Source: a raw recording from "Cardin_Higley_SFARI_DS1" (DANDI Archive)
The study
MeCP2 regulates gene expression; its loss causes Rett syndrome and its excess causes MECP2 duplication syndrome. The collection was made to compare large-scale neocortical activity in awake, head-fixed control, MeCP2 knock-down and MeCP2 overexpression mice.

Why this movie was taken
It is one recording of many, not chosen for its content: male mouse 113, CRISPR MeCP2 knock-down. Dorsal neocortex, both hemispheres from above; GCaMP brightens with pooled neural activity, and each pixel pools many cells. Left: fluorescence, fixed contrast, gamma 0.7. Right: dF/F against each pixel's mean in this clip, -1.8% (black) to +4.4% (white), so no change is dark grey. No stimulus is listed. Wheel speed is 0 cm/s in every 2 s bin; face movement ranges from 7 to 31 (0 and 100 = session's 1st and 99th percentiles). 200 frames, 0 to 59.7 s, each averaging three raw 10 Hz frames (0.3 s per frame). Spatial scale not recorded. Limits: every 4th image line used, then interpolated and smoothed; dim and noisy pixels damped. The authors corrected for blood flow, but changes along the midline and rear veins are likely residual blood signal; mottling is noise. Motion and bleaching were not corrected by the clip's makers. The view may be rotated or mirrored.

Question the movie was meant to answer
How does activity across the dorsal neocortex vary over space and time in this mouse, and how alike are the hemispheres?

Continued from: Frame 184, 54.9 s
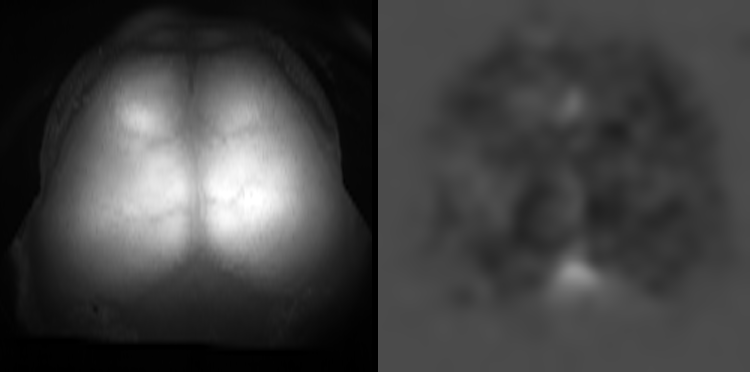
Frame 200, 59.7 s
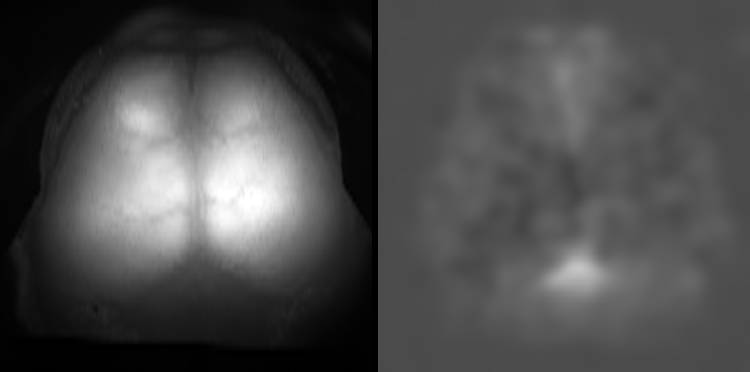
The cortex leaves its shared low and ends the recording near average, without another large posterior burst. Both hemispheres dip again at 55.5 s, jump to nearly 1% above average at 56.1 s and are slightly raised at 56.4 s, with central areas lagging on both sides. This rapid reversal argues against bleaching as the cause of the 54.9 s low and still allows a return of shared excitatory drive.

Veins then dominate: by 57.3 s the sagittal sinus and confluence are very bright. At 58.2 s frontal and anterolateral cortex rises to about 1% above average while the posterior cortex sits at or slightly below it, in closely mirrored form. Because the sagittal sinus is brighter still, blood could explain much of this rise. The activity then shifts back: at 59.1 s paired central patches and posteromedial cortex are about 1% raised while frontal areas have faded, and the sagittal sinus has dimmed. Frontal and then central and posterior firing would fit a small movement, since face movement is moderately raised in this bin, but it is a guess. By 59.4 s the rise has ended.

The confluence falls to near average at 58.8 s and is bright again by 59.7 s, so its steadiness in my last note did not continue. Across the clip the hemispheres match in broad swings and differ mainly in small, local ways. Without a control, neither can be attributed to MeCP2 knock-down.

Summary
The dorsal neocortex is a sheet of neurons driven by thalamus, long-range cortical connections and neuromodulators, with callosal axons linking its hemispheres. GCaMP reports their pooled activity, here mixed with residual blood signal. While the mouse sat still, both hemispheres mostly fluctuated together within about 1% of average, with the deepest shared lows at 4.2, 27.3 and 37.2 s. Nearly the whole cortex rose about 2% at 10.5 s, during raised facial movement, and was only slightly raised by 11.4 s. Posterior cortex, probably visual and retrosplenial, became modestly active near 8.7–9.0, 18.0, 24.6, 30.9 and 38.1–38.7 s while frontal areas stayed near or below average; a sinus confluence darker than its flanks favours a neural source. The strongest probably neural burst, about 3–4%, came at 41.7 s and ended within a second. The larger 43.5 s event passed the display ceiling, but signal beyond the cortex and its abrupt collapse suggest that blood contributed heavily. Frontal cortex rose while posterior cortex did not at 33.6, 35.4 and 54.0 s. The sinus confluence moved from very dark in the first 8 s to persistently bright after 43 s. Most cortex ended near average.

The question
The movie answers partly. Spatially, activity ranges from nearly cortex-wide (10.5 s) to posterior-dominant (38.1, 41.7 s), with posteromedial patches at 39.0 s, and frontal-dominant (35.4, 54.0 s). Temporally, it shows small swings over seconds and larger events lasting about a second or less. Mirror areas follow each other closely, with correlations of 0.92 to 0.98. Much of that is a signal shared by the whole sheet: once the cortex-wide average and the sinus signal are removed, mirror areas still correlate at about 0.8 or more medially and frontally but only about 0.3 laterally. Differences are brief and change sides: the hemisphere with the bright frontal patch was higher at 8.7 and 10.8–11.4 s, the other at 24.3 and 41.7–42.0 s, where posterolateral cortex differed by almost 1%. Saturation hides peak differences at 43.5 s. A still control mouse from the same collection shows similarly high mirror correlations and posterior pulses, so nothing here can be attributed to MeCP2 knock-down; that needs groups of mice.

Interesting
First, posterior pulses recur and twice narrow to paired medial patches (39.0, 42.6 s). They could reflect a visual–retrosplenial network event. In sleeping or anaesthetised mice this network is among the most activated around hippocampal ripples (PMC7096182), but awake ripples bring mainly retrosplenial deactivation in voltage and activation in glutamate signals (PMC9876570), so ripples are only one candidate. I am moderately confident that the pulses are neural, less so at 42.6 s. Hippocampal or thalamic recording and a finer face trace would test this.

Second, frontal and posterior cortex sometimes move in opposite directions on both sides. The frontal rise near 35 s coincides with the highest facial movement of the clip, the one at 54.0 s with almost the lowest, so they may have different causes. Motor cortex firing is plausible but unproven, because residual blood also varies by region. Whisker tracking at frame rate would help.

Third, veins and cortical margins brighten together after or between posterior events (39.9, 43.2, 45.3–45.6 s). Vessels show no sideways displacement, which leaves imperfectly corrected blood flow or a slight focus change. In mouse cortex, calcium-insensitive GFP can brighten by about 1% with movement (PMC12119086), as large as many swings here. The pattern is clear, but its cause is uncertain; a calcium-independent channel or GFP mice under this correction would help.

